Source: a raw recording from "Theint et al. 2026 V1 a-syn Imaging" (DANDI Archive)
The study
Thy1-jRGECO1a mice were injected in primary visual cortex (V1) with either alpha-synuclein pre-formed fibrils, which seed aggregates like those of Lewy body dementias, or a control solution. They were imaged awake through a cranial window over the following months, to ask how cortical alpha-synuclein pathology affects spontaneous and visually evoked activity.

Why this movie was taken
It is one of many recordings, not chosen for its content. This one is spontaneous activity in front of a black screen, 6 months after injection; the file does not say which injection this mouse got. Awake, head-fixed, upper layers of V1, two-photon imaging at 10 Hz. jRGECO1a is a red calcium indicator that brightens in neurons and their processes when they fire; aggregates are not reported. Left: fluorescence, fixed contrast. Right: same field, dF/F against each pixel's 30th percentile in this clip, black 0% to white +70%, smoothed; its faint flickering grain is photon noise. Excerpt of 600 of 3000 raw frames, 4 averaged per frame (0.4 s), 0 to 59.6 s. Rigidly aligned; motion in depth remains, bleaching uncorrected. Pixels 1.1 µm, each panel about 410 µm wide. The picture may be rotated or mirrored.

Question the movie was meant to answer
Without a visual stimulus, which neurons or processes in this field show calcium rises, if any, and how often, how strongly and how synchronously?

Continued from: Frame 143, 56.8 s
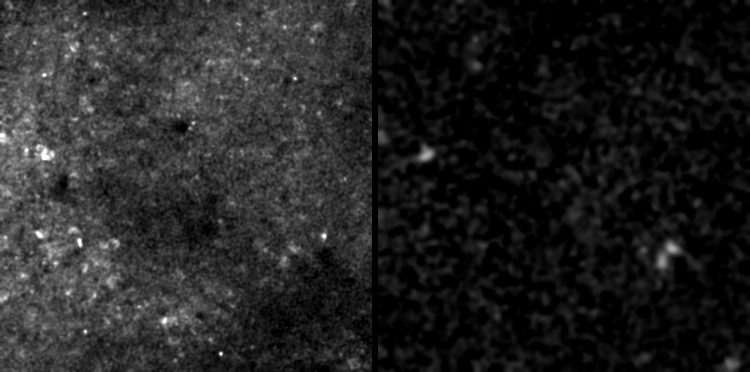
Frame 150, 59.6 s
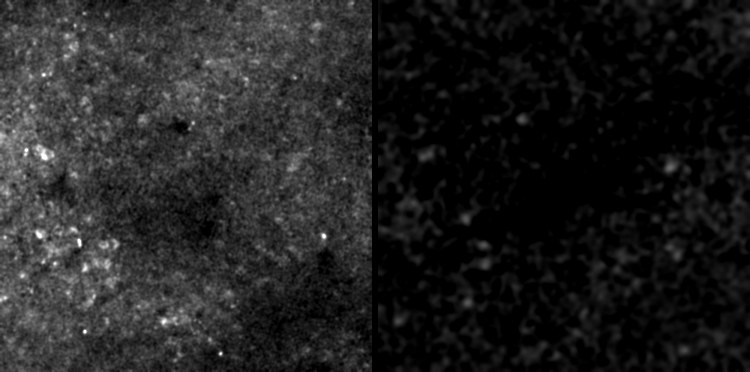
The network falls almost silent, then two distant neurons fire strongly in overlapping bouts. One of the adjacent pair bordering the dim zone peaks at about +60% at 57.2 s while its partner fades and the field drops to baseline. Different time courses favour separate neurons. By 57.6 s nothing stands out.

At 58.4 s the gap-side cell jumps to about +60%, stays there at 58.8 s and is falling at 59.2 s. The dim-zone cell climbs from about +65% to about +105% at 58.8 s, then declines to about +30% by 59.6 s. This is the second strong burst they share within ten seconds, after 49.6 s. A body beside another gap stays weakly raised. At 59.6 s central tissue darkens, and one of the sources of 6.0 s reappears at about +30%.

Over this minute a small set of neurons bursts briefly and repeatedly, often above +70%, with overlap limited to a few cells and no clear population burst. The unknown injection prevents attributing this pattern to alpha-synuclein.

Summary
Neurons in upper V1 keep spiking without visual input. Each burst admits calcium, brightens jRGECO1a, and fades within a frame or two; in Thy1 lines the signal halves in about 0.1–0.2 s (PMC6181368), so signals lasting a second or more imply continued spiking. Over this minute a small set of scattered cells fired, most of them several times, while the rest stayed near baseline.

A body cut by the field edge was repeatedly active from 2 to 16 s and again at 38.4 and 43 s. A far cell fired at 4.8, 7.2, 34.0–34.8, 37.6 and 43.6 s; a cell in the cell-rich side at 7.6, 16.4, 43.6–44.8 and 46.4 s; the gap-side cell at 18.4, 32.0, 39.6, 43.6, 49.6, 54.8 and 58.4 s; and the dim-zone cell at 20.0, 22.0, 23.2, 44.0, 45.6, 49.6 and 58.8 s. The cell bordering the central dark area gave one strong burst, at 37.2 s. A lull ran from about 27 to 32 s.

A diffuse oblique rise recurred and collapsed, notably at 12.0, 22.4, 32.8, 45.2 and 56.8 s. Steady points inside the strip brighten with it, while more than a hundred outside show no collective change, so changing shade from an overlying vessel, as described for two-photon imaging (PMC12119086), fits better than whole-field depth movement. Local tissue movement or neuropil input in the strip is not excluded. The rise at 22.0 s differs: the whole field lifted 8–12% without the steady points brightening, probably neuropil calcium.

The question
The movie answers it largely for strong somatic events. About 15 soma-sized sites exceed +45% after smoothing, and 13 of them do so or come close more than once. Peaks measured from raw fluorescence are commonly +45–100% and up to about +135% (dim-zone cell, 22.0 s); two of the brightest sites exceed the recorded range. Strong events appear somewhere every few seconds; 33.2, 48.0 and 57.6 s show near-silence. Overlap reaches four or five of 17 tracked sites (4.4, 5.6, 43.6–44.0 s), no more than expected when each site's activity is shifted randomly in time, so no population burst is shown. Four-frame averaging and noise limit exact rates, and processes are unresolved. With the injection unknown, nothing here bears on alpha-synuclein's effect.

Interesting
1. A few cells carry most of the visible firing. The same positions, to within about 2 µm, light up again after gaps of up to 40 s. Confidence is high for repetition, moderate for a skewed population, since weakly firing cells are invisible here. Test: motion-corrected traces from all 3000 raw frames and repeated sessions.

2. The gap-side and dim-zone cells, about 320 µm apart, tend to rise in the same frames (19.6, 49.6, 58.4–58.8 s; zero-lag correlation about 0.5). Among all pairs this stands out after removing strip and steady-point signals, but not clearly without that step, and both lie beside dark areas where tissue pulsation could act. Confidence is low to moderate. Test: longer recordings with a calcium-insensitive channel.

3. Two recordings from this mouse three months earlier, analysed the same way, show 57 and 73 strong sites and up to 14–15 active at once, against 15 and five here. Depth, window clarity or behavioural state could differ as much as the network. Confidence is high for the difference between clips, low for its cause. Test: the same cells followed across months with pupil and running records, and the injection unblinded.

